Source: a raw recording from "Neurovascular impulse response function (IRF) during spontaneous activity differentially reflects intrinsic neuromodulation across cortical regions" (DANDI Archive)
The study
The authors image the dorsal cortex of awake, head-fixed mice with a wide-field microscope and ask whether the coupling between neuronal activity and blood vessels depends on neuromodulation and arousal, and differs across cortical regions.

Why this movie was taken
It is one of many recordings of spontaneous activity, not chosen for what it shows and possibly uneventful; no stimulus is given. Male Thy1-jRGECO1a mouse, inferred to be Thy1_280 with a norepinephrine sensor; the file says Thy1_293 with an acetylcholine sensor, but labels appear swapped, so behaviour traces are left out. Four simultaneous panels show the same hemisphere (front up, midline left; possibly rotated or mirrored): neuronal calcium (-3.9 to +5.9% dF/F), probable norepinephrine (GRAB-NE, -3.1 to +6.3%), total hemoglobin, i.e. blood volume (-3.3 to +2.5 uM), and deoxyhemoglobin (-5.3 to +4.7 uM). Brighter means more; mid-grey is not exactly zero. Black is outside the mask. Images are change from baseline, smoothed, two 10 Hz frames averaged (0.2 s per frame), 0 to 37.4 s. Single cells are not resolved; no motion or bleaching correction was added. Vessel outlines or dimming in panels 1-2 can be artefacts. Spatial scale not recorded.

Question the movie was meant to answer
How do calcium, the neuromodulator signal and hemoglobin vary over time and across the cortex, and how do they relate to each other?

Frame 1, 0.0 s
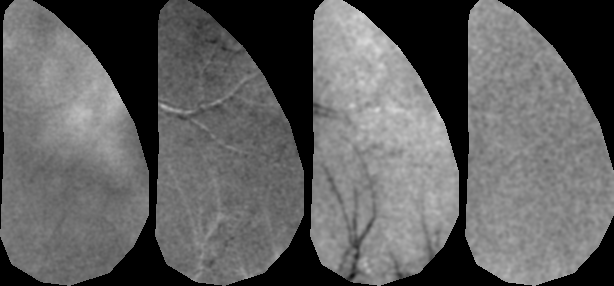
The dorsal cortex of this awake mouse couples three players. Pyramidal neurons expressing Thy1-jRGECO1a report population spiking and dendritic input as calcium. Locus coeruleus axons release norepinephrine across the cortex as arousal shifts, probably what the GRAB sensor reads here. Pial and penetrating vessels supply the blood. In other work, active neurons and their neighbours relax arteriolar smooth muscle within about a second; blood volume rises, and inflow exceeding oxygen use then washes out deoxyhemoglobin. Norepinephrine can oppose this by constricting arterioles. With no stimulus, the recording tests how these signals track one another spontaneously, and where.

At the start, the cortex is near baseline but not uniform. Neurons in a lateral patch midway along the hemisphere, probably sensorimotor cortex, are more active than the quieter posterior cortex. Norepinephrine looks low, particularly in front; the sharp vessel outlines there are probably residual hemoglobin absorption rather than transmitter. Blood volume is slightly higher in frontal and lateral tissue, while branching vessels converging at the posterior edge hold less blood than their baseline. Deoxyhemoglobin is nearly even, so no strong regional oxygenation response is under way. One frame cannot say whether the calcium patch is driving the anterior blood volume.

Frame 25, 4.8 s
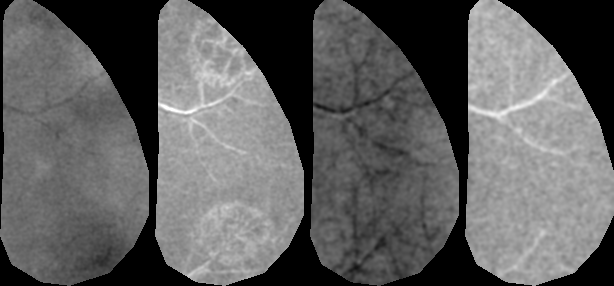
The cortex passed through a burst of activity into a quieter, less oxygenated state. Calcium rose almost together in medial and central cortex and along the posterolateral rim, from 0.2 to 0.6 s, spread across the hemisphere, peaked near 1.6 s and was back to its starting level by 4.0 s. Blood volume rose from 0.6 s and was highest at 1.0 to 1.2 s, roughly half a second after the calcium onset, as neurovascular coupling would give. Deoxyhemoglobin was already falling at 0.2 s, in tissue and especially in a large branching vessel, probably a vein, so earlier inflow must also have contributed; near-even deoxyhemoglobin at 0.0 s did not mean a quiet oxygenation state.

Blood volume then sank to its low at 4.2 s and deoxyhemoglobin accumulated in the same vessel by 4.8 s, as expected when inflow drops. The norepinephrine signal climbed from about 2.6 s and held a plateau from 4.0 s. Blood loss began before this climb, so norepinephrine may have deepened a constriction but probably did not start it. Less hemoglobin absorption would give the same mirror-image rise, particularly in the vessel-like meshes, so release is not established here.

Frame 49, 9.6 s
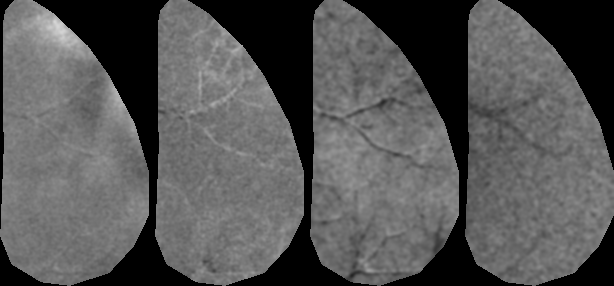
The cortex climbed out of its poorly oxygenated trough before the next neuronal burst, and that burst then brought a brief loss of blood followed by refilling. Blood volume stayed low until 6.6 s, recovering earliest in frontolateral cortex and last in posterior vessels. By 7.2 s it was close to baseline and deoxyhemoglobin had dropped, as expected when arterial inflow washes it out. Neurons fired broadly at 7.8 to 8.2 s, strongest in medial and posterolateral cortex, too late to cause that refilling.

Blood volume fell by about 0.9 uM within the first 0.4 s of the burst and deoxyhemoglobin briefly rose; by 8.6 s blood volume had recovered, and deoxyhemoglobin reached a low near 9.0 s. The delayed refill and washout fit neurovascular coupling, whereas the initial dip suggests pressure, movement or a fast constriction. By 8.8 s calcium had fallen and a posterolateral patch was suppressed.

The norepinephrine signal fell from 4.8 to 8.8 s, its posterior patch fading by 8.0 s. Rising hemoglobin absorption would dim the sensor, but the signal did not rise when blood was lost at 8.0 s, so some of the decline is probably real. By 9.6 s blood volume was falling again and calcium persisted mainly at the frontolateral edge.

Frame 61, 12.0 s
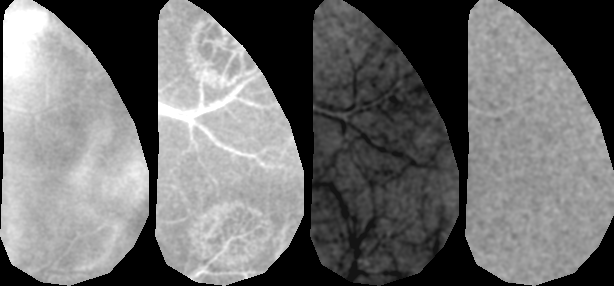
The cortex flips from a brief silence to a widespread activation while its blood supply shrinks. Neurons first fire broadly but moderately at 9.8 to 10.0 s; blood volume drifts down until 10.4 s and regains only about 0.7 uM by 10.8 s. At 11.6 s central cortex, probably sensorimotor, falls quiet within 0.2 s, with lateral neurons largely spared. Frontal and lateral neurons then fire at 11.8 s, and by 12.0 s calcium is raised across most of the hemisphere, strongest in anteromedial, probably secondary motor, cortex. An arousal surge or movement onset could do this; so could a local down state and its rebound, known from quiet wakefulness [PMC8417369].

Blood volume drops hemisphere-wide by about 0.8 uM between 11.6 and 11.8 s, most clearly in posterior vessels. Any dilation from the burst would still be to come. Deoxyhemoglobin rises by about 1 uM, so all of the loss is oxyhemoglobin, consistent with arterial constriction or with pressure emptying the vessels.

The norepinephrine signal steps up at 11.4 s, before this drop, and climbs again by 12.0 s. The first step has no matching blood loss, which modestly favours release that could constrict arterioles; the bright vessel outlines are probably absorption.

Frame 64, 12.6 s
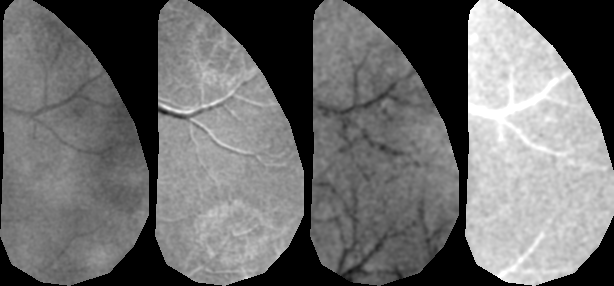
The burst ends within half a second, leaving the cortex poorly oxygenated. Frontolateral neurons quiet first, while anteromedial cortex still leads at 12.2 s. Anteromedial and posterolateral neurons are still active at 12.4 s, and by 12.6 s calcium is near baseline almost everywhere.

Blood volume partly recovers from its 12.2 s low but stays depressed, while deoxyhemoglobin climbs hemisphere-wide, most steeply in the large branching vessel and a posterior vessel, supporting their identity as veins. Deoxyhemoglobin first rises while total hemoglobin is flat, so oxyhemoglobin falls until about 12.4 s: probably oxygen extraction outpacing reduced inflow, or venous blood pooling as pressure changes. By 12.6 s the two rise about equally, so oxyhemoglobin has stopped falling but has not recovered, and no dilation yet answers this burst.

The norepinephrine signal stays high through 12.4 s, then drops abruptly by 12.6 s. GRAB-NE usually releases its ligand over a second or so, so returning hemoglobin absorption probably contributes. Paired bright and dark edges along the vein mean the brain is slightly displaced, but a similar slow sway was present in the quieter stretches before, so it does not show that the mouse moved here.

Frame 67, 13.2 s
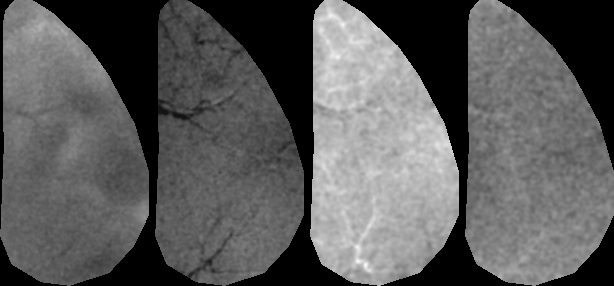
The blood supply to the cortex rebounds hemisphere-wide, and the rise again follows the neuronal burst by about a second, as expected of neurovascular coupling. Slender branching vessels fill first at the posterior edge by 12.8 s, when lateral and frontal tissue is also gaining blood, then in anterior cortex by 13.0 s. They gain blood volume with no matching deoxyhemoglobin and run separately from the posterior vein, so they are probably dilating arteries. Tissue deoxyhemoglobin falls to about baseline while the large veins clear slightly later, fading at 13.0 s and matching tissue by 13.2 s: oxygenated inflow reaches the capillaries, then the veins. Such rapid clearing suggests that released constriction or a pressure rebound also contributes.

Norepinephrine signal keeps falling, lowest in front. Dark vessels there point to hemoglobin absorption, so how much transmitter actually declined is uncertain.

Neurons are not simply silent: anteromedial activity returns at 12.8 to 13.0 s, then weakens, while a lateral patch brightens briefly and is suppressed by 13.2 s.

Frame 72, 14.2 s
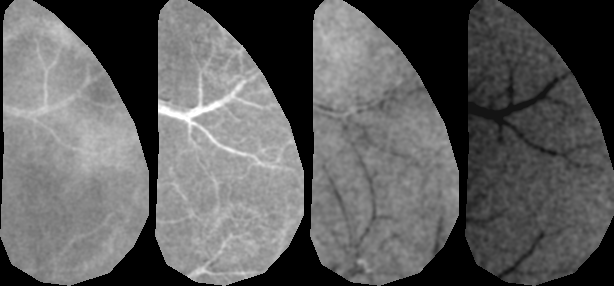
The cortex is now flushed with oxygenated blood while the dilation behind it is already ending. Deoxyhemoglobin drops first in the large vein and its tributaries at 13.4 s, then across tissue, reaching its low around 13.8 to 14.0 s, after blood volume was high at 13.2 s. The vein loses deoxyhemoglobin far more than total hemoglobin, so oxyhemoglobin is replacing it: the delayed venous washout of the preceding inflow.

Blood volume declines from 13.6 s, and by 14.0 s slender posterior vessels fall below baseline without matching deoxyhemoglobin loss, suggesting that arteries are re-constricting. Frontal tissue keeps more blood.

The norepinephrine signal climbs tissue-wide, so renewed release could be driving this constriction. But its brightest branches trace the vein, marking a hemoglobin artefact shared with calcium, and falling hemoglobin absorption could also lift the diffuse signal.

Lateral neurons fire at 14.0 s while medial neurons behind the vein quiet; by 14.2 s the activity has extended medially with no loss of strength, too late to explain this washout.

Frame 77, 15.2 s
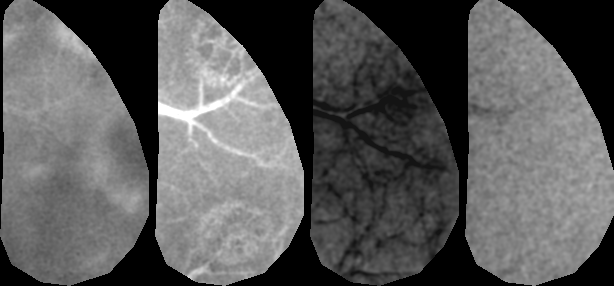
The cortex loses its oxygenated surplus as constriction spreads from individual arteries to the whole hemisphere. Slender posterior arteries keep losing blood through 14.8 s, and frontal tissue gives up its excess last. Between 14.8 and 15.2 s the fall steepens everywhere, and now the large vein and its tributaries empty too. Deoxyhemoglobin meanwhile returns to about baseline, in tissue first and in the vein last, so oxyhemoglobin accounts for the loss. Reduced inflow probably drains the veins passively, although such a fast, global drop, like that at 11.8 s, could also involve pressure or movement.

The norepinephrine signal rises as blood is lost and is highest at 15.0 s; a lower value at 15.2 s is within its frame-to-frame scatter. Release that adds to the constriction and fading hemoglobin absorption would look alike here, and the vein and mesh outlines are absorption.

Neurons in a central to lateral patch around the lower vein tributary stay active from 14.2 to 14.8 s, then activity moves to the lateral edge at 15.0 s and posterolaterally by 15.2 s, leaving a suppressed lateral patch. No local blood increase answers that firing, so the global constriction may be masking it.

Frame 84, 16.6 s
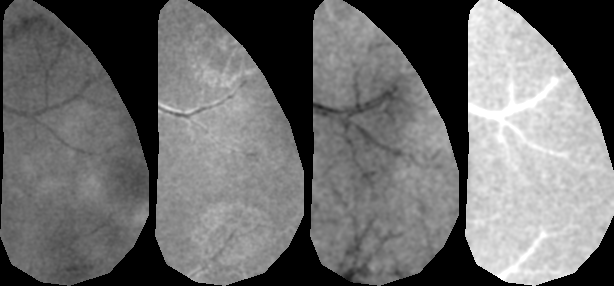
The cortex pays for the constriction with a marked loss of oxygenation. Blood volume reaches its low near 15.8 s and stays near it until 16.2 s, while deoxyhemoglobin climbs from baseline, first outlining the large vein at 15.6 s, then rising throughout tissue to a high at 16.4 to 16.6 s. The vein gains deoxyhemoglobin even though its total hemoglobin is reduced, so it is losing oxyhemoglobin: slower capillary flow probably lets tissue extract more oxygen from each red cell. From 16.4 s tissue blood volume recovers, earliest laterally, but deoxyhemoglobin has not yet cleared; washout lags refilling, as in the earlier cycle.

Posterolateral neurons fire from 15.4 to 16.0 s, most strongly at 15.6 to 15.8 s with the lateral edge joining in, and the activity fades by 16.2 s. The burst may aid lateral refilling, but recovery is hemisphere-wide. The later calcium decline is partly uncertain, because deoxyhemoglobin absorption now darkens vessels there. Norepinephrine signal falls from 16.2 s as blood returns, consistent with waning constrictor drive or returning absorption.

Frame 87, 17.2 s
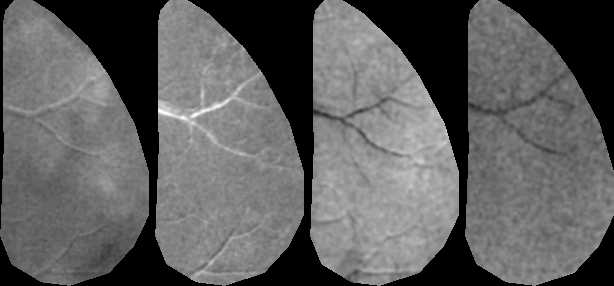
The cortex repays its oxygen deficit: deoxyhemoglobin falls from its high to below baseline in 0.6 s. Tissue blood volume rises mainly up to 17.0 s, laterally first, then levels off while deoxyhemoglobin keeps falling, so inflow is exchanging oxygenated for deoxygenated blood. Slender posterior vessels refill by 17.0 s without matching deoxyhemoglobin, again suggesting arteries. The lower vein tributary clears toward its far end at 17.0 s and the trunk by 17.2 s, consistent with fresher blood draining toward the midline. The vein still holds less total hemoglobin than baseline. Pressure could add to this speed, but the paired vein edges are no clearer than in the ongoing slow sway and do not show it.

Frontolateral neurons fire at 17.0 s, then weaken, while posterolateral neurons are suppressed, less deeply by 17.2 s. The frontolateral firing follows the refilling and cannot have started it.

Norepinephrine signal dips in front at 17.0 s and partly recovers, ambiguous against changing absorption. The vein brightens in both fluorescence signals as its deoxyhemoglobin clears, confirming residual absorption there.

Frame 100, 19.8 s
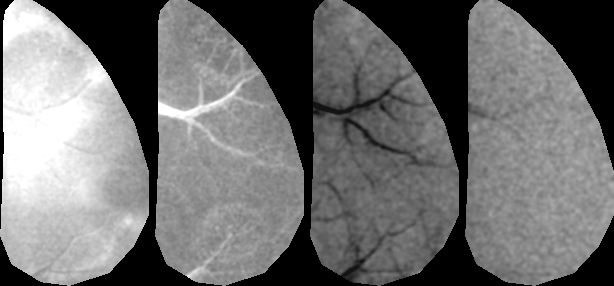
The cortex runs another constriction and refill, then erupts into the strongest neuronal burst so far. Blood volume falls from 17.4 s to a low near 18.2 s, emptying slender posterior arteries. Deoxyhemoglobin accumulates in tissue by 18.4 s and in the large vein by 18.8 s, when blood volume is already rebounding; by 19.4 s washout has returned it to about baseline.

Norepinephrine signal rises only from 17.8 s, so it probably sustains rather than starts this constriction. Its tissue-wide level is clearly higher at 18.4 s than at 19.8 s despite similarly low blood volume, which favours some real release, although vessel meshes remain artefact.

At 18.4 s medial and frontal cortex falls quiet, and at 18.6 s frontal and lateral neurons fire strongly, with medial and posterolateral cortex following by 18.8 s: the same silence and rebound as at 11.6 to 12.0 s. Blood volume rises during this burst. At 19.6 s lateral and frontal neurons fire again, and by 19.8 s neurons are active almost everywhere, strongest medially behind the vein. Now blood volume drops, by about 0.7 uM between 19.4 and 19.8 s, especially in the vein, with little deoxyhemoglobin change. A broad burst can thus meet either gain or loss of blood, so a shared arousal or movement event is only one possible link.

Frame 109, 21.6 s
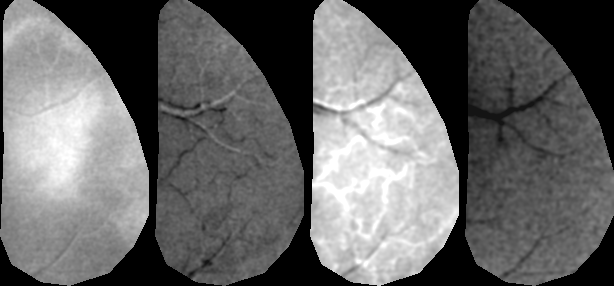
The cortex mounts its clearest neurovascular response so far: the burst at 19.8 s is followed about a second later by strong arterial dilation. Neurons ease by 20.4 s but stay active behind the vein, then fire harder there from 20.8 to 21.4 s while a lateral patch is much quieter. Blood volume climbs from 20.0 s, is still below baseline at 20.4 s and above it by 20.8 s. Winding central arteries near the active cortex fill first, while slender posterior vessels lag behind their surroundings until about 21.6 s. This order favours local signalling from active tissue, perhaps conducted along the arterial wall. The second burst is too late to start the dilation but may drive its surge by 21.6 s.

Deoxyhemoglobin falls in tissue from 20.8 s, then sharply in the vein from 21.2 s, as oxygenated inflow washes through. Norepinephrine signal declines mainly after 21.0 s, so withdrawal probably did not trigger the dilation; dark arterial outlines show that hemoglobin absorption contributes to the drop.

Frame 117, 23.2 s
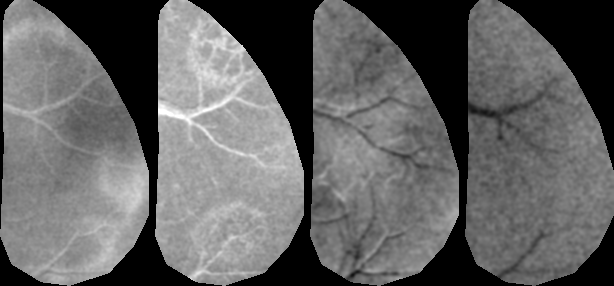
The local dilation peaks, then gives way to hemisphere-wide constriction. Medial neurons behind the large vein fire hardest at 21.8 s, and tissue blood volume peaks in that same territory at 22.2 s, strengthening the case for local neurovascular coupling. Deoxyhemoglobin falls furthest in nearby tissue and the vein as oxygenated inflow washes through.

Blood volume then drops in front by 22.6 s and almost everywhere by 23.0 s. Posterior arteries are below baseline by 22.8 s, while the central winding arteries stay fuller than the tissue around them, perhaps held open by signals from the recently active cortex. The posterior vein remains full but low in deoxyhemoglobin, still draining the earlier inflow. Tissue deoxyhemoglobin returns toward baseline by 23.2 s, before the large vein.

Norepinephrine signal rises mostly after 22.8 s, once constriction has begun, so release may reinforce it; the vessel meshes remain artefact. Posterolateral neurons fire at 23.0 s as lateral neurons ahead of them become suppressed, without stopping the global blood loss.

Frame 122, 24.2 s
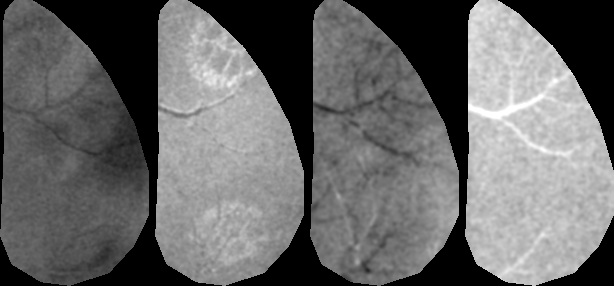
The cortex runs into oxygen debt after the constriction, and its arteries begin to reopen only at the end. Blood volume stays low, with its trough near 23.8 s, while deoxyhemoglobin returns to about baseline by 23.6 s and climbs steeply by 24.0 s. The large vein fills with deoxyhemoglobin despite reduced total hemoglobin, consistent with greater oxygen extraction during slow flow. By 24.2 s slender posterior arteries refill while the nearby vein remains depleted, so inflow again appears to recover first.

Posterolateral neurons remain active, then a strong lateral burst with weaker anterior activity peaks at 23.8 s and is gone by 24.0 s. It is too late to explain the oxygen loss already under way. Lateral neurons are suppressed by 24.2 s; deoxyhemoglobin absorption probably contributes to the wider dimming.

Norepinephrine signal eases only slightly in tissue. The vein's reversal there is artefact, but the frontal and posterior patches persist through it, so they may partly mark uneven sensor expression rather than absorption alone.

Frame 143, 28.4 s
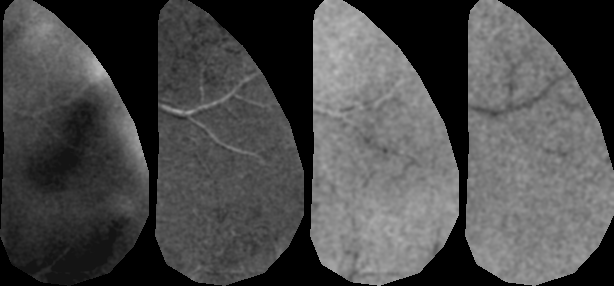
The cortex stalls in constriction, then refills after renewed neuronal bursts. The arterial refilling at 24.2 s does not last: deoxyhemoglobin eases by 24.8 s, but slender posterior arteries have faded by 25.6 s and blood volume stays low through 27.0 s. Firing is patchy until 26.0 s, when most of the cortex except its lateral rim falls silent for about 0.2 s. At 26.2 s lateral, then frontal, neurons surge while a central medial patch stays suppressed until 26.8 s, repeating the silence and rebound of 18.4 to 18.6 s. By 27.0 s activity is strongest ahead of the vein, and norepinephrine signal climbs from 26.4 to 27.0 s with no fall in blood volume, which favours real release, perhaps with arousal.

Tissue blood volume rises from 27.2 s and is above baseline by 27.6 s, notably in front, consistent with neurovascular dilation. Deoxyhemoglobin peaks near 27.4 s, especially in the vein, and washes out below baseline by 28.4 s.

Norepinephrine signal falls by 24.8 s without more hemoglobin, suggesting real decline. Its plunge by 27.6 s is partly absorption, blackest over the deoxygenated vein.

At 28.4 s neurons become deeply suppressed centrally and posterolaterally as blood volume falls 0.8 uM hemisphere-wide. Hemoglobin is too even across the cortex to explain those patches, so this quieting is probably genuine.

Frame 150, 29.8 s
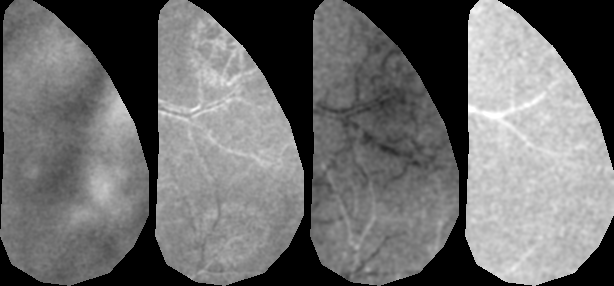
The cortex re-constricts unevenly and slides back into oxygen debt. The winding central arteries, already low at 28.4 s beside the suppressed neurons, empty further, and surrounding lateral tissue loses blood from 28.8 s. Meanwhile slender posterior arteries hold their blood, standing out against emptier tissue through 29.8 s. This reverses the order at 23.2 s, so arterial segments are probably under local control rather than following one fixed sequence.

Deoxyhemoglobin rises throughout tissue between 28.8 and 29.2 s, then climbs steeply in the large vein by 29.8 s as blood volume falls, again consistent with greater extraction from slower flow.

Lateral-edge neurons burst at 28.6 s, straight after the deep silence at 28.4 s, but the same territory is suppressed by 29.2 s and shows no local dilation. A more medial lateral strip activates from 29.4 s while frontolateral neurons stay deeply quiet until after 29.6 s.

Norepinephrine signal jumps tissue-wide at 29.8 s with no further blood loss, as calcium recovers, favouring some release after constriction began. Its dark posterior branches mirror the blood-filled arteries and are absorption.

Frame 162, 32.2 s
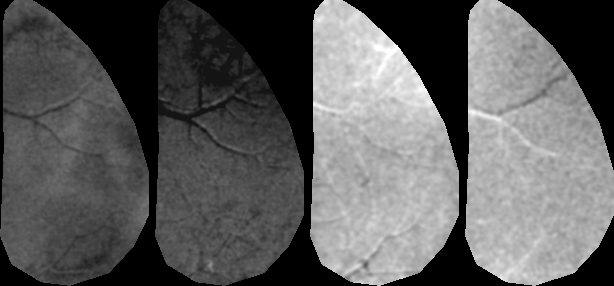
Frontal cortex dilates its own vessels ahead of the rest of the hemisphere, the clearest regional neurovascular response so far. Frontolateral neurons fire from 30.0 to 30.8 s, with frontal cortex briefly joining, while medial cortex behind the vein is suppressed. Frontolateral tissue and a branching vessel there, probably an artery because it gains no matching deoxyhemoglobin, refill from 30.4 s, pass baseline by 30.8 s and peak near 32.0 s. Central and posterior blood volume instead dips at 31.4 s without a norepinephrine rise, so this constriction needs no visible surge. Blood volume becomes raised nearly everywhere by 32.2 s, after weak, broader calcium recovery at 31.4 s.

The veins record this difference: by 32.2 s the anterior branch has cleared below baseline, while the posterior tributary and shared trunk still carry deoxygenated blood toward the midline.

Norepinephrine signal falls by 30.6 s as blood returns. The frontal patch's reversal from bright to dark with local filling points to absorption there; its unchanged rounded outline still fits stronger sensor expression, which would make vessel shadows more visible inside it.

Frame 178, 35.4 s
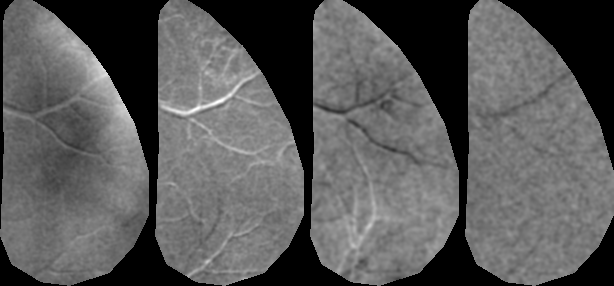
The cortex runs another full cycle of constriction, oxygen debt and refill, poorly matched to where neurons fire. Inflow first finishes its washout: deoxyhemoglobin is lowest at 32.8 to 33.2 s, especially in the large vein. Lateral neurons fire between 32.6 and 33.2 s, yet blood volume falls there and centrally by 33.8 s, so global constriction again overrides any local dilation. Deoxyhemoglobin then surges by 34.4 s, and the posterior tributary gains it despite losing total hemoglobin, as expected of slow venous flow. Blood volume recovers by 34.8 s. Its lows at 31.4 and 34.0 s are far closer together than the roughly 0.1 Hz vasomotion known from other work [PMC11023696], so pressure, breathing or neural drive may be pacing it instead.

By 35.4 s neurons along the frontolateral edge begin to fire while central neurons are suppressed. Frontal tissue and the vein lose blood, but slender posterior arteries stay full, supporting segmental control. Norepinephrine signal exceeds its 34.4 s level although blood volume was lower then, which hints at real release but is close to the signal's frame-to-frame scatter; vein outlines remain artefact.

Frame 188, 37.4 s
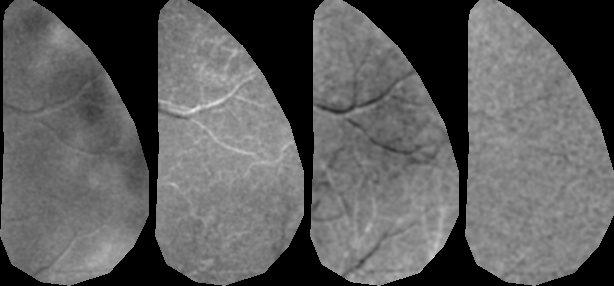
The cortex pays off one more oxygen debt, then ends with blood favouring its posterior half. The lateral-edge burst peaks at 35.6 s and blood volume falls nearly everywhere in that same 0.2 s, slender posterior arteries emptying last. It recovers by 36.6 s, dips again at 36.8 s and partly returns. Deoxyhemoglobin meanwhile climbs to its high at 36.2 to 36.4 s, most in the large vein. By 36.8 s only the vein's medial end still carries the excess, again consistent with fresher blood draining toward the midline.

Posterolateral-rim neurons fire at 35.8 s, followed by a small lateral focus at 36.4 s that broadens by 36.8 s. Nearby tissue and slender edge vessels fill by 36.6 s, as expected of local neurovascular coupling to the rim firing. Frontal vessels show no comparable surge after the stronger frontolateral and lateral burst, so firing alone does not predict dilation. Posterior neurons active at 37.4 s are too late to have started the filling.

Norepinephrine signal falls at 36.2 s with blood volume still low, and is low again at 36.8 s despite lost blood, suggesting some real decline. Its later frontal and lateral excess mirrors the lower blood volume there, so it may be absorption.

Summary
The awake cortex kept cycling its blood supply while its neurons fired in brief, shifting patches. Arteries dilate and deliver oxygenated blood, which washes deoxyhemoglobin from tissue and then veins; when they constrict, slower flow lets tissue extract more oxygen. Blood volume lows came about 2 to 4 s apart, and deoxyhemoglobin moved oppositely about 0.6 s later, peaking at 12.6, 16.4, 24.2, 27.4 and 34.4 s and clearing after refilling (14.0, 22.0, 33.0 s).

Neurons fired broadly near 1.6, 8.0, 12.0, 18.6 and 19.8 s. Medial firing from 19.8 s was followed by nearby arterial filling at 20.8 to 22.2 s, and frontolateral firing from 30.0 s by frontal filling from 30.4 s. Other refills preceded firing, and lateral firing near 15 and 33 s met global constriction. The probable norepinephrine signal was high when blood volume was low. By 37.4 s, blood favoured the posterior half and deoxyhemoglobin was nearly even.

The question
The movie answers this partly. Coupling differed by region: in medial cortex behind the vein, blood volume followed calcium by 0.6 to 1.0 s (correlation about 0.5, or 0.3 without 19 to 24 s), but hardly at all laterally. Other clips from this and three other mice show the same medial excess. Much of the blood signal is hemisphere-wide and masks local responses; subtracting it uncovers delayed coupling in frontal cortex too. A global component that tracks arousal is known from other work [PMC4922613]. The neuromodulator relation stays unresolved. Its opposition to blood volume (correlation about -0.8) is what constriction predicts but also what absorption produces, and such occlusion can explain much of a GRAB signal [PMC12119086]. The signal rose without blood loss at 27.0 and 29.8 s, which favours some real release. Its identity is inferred, and one short run without behaviour cannot establish cause or state dependence.

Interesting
1. The cortex lost 0.7 to 0.9 uM of blood within about 0.4 s as broad bursts began at 7.8, 11.8 and 19.8 s, but not at 18.6 or 27.0 s. Across the ten sharpest calcium rises this dip was within chance, whereas the gain about a second later was somewhat beyond it. I am confident of the losses, not of their link to firing; slow sway of the brain was present throughout and did not mark them. Record pressure, breathing and movement, and block adrenergic receptors.

2. Arterial territories changed their order: central winding arteries stayed dilated after posterior ones emptied at 23.2 s, but emptied first at 28.4 to 29.8 s. Segments may be controlled locally. I am moderately sure; arterial identity is inferred. Image diameter and flow with two-photon microscopy while stimulating single territories.

3. Central or medial neurons fell silent within 0.2 to 0.4 s at 11.6, 18.4, 26.0 and 28.4 s, and each time lateral neurons fired 0.2 s later. This resembles the local down states and rebounds of quiet wakefulness [PMC8417369], an alternative to arousal surges. The sequence is clear; its nature is a guess. Record spikes and brain state there, and silence or activate interneurons.

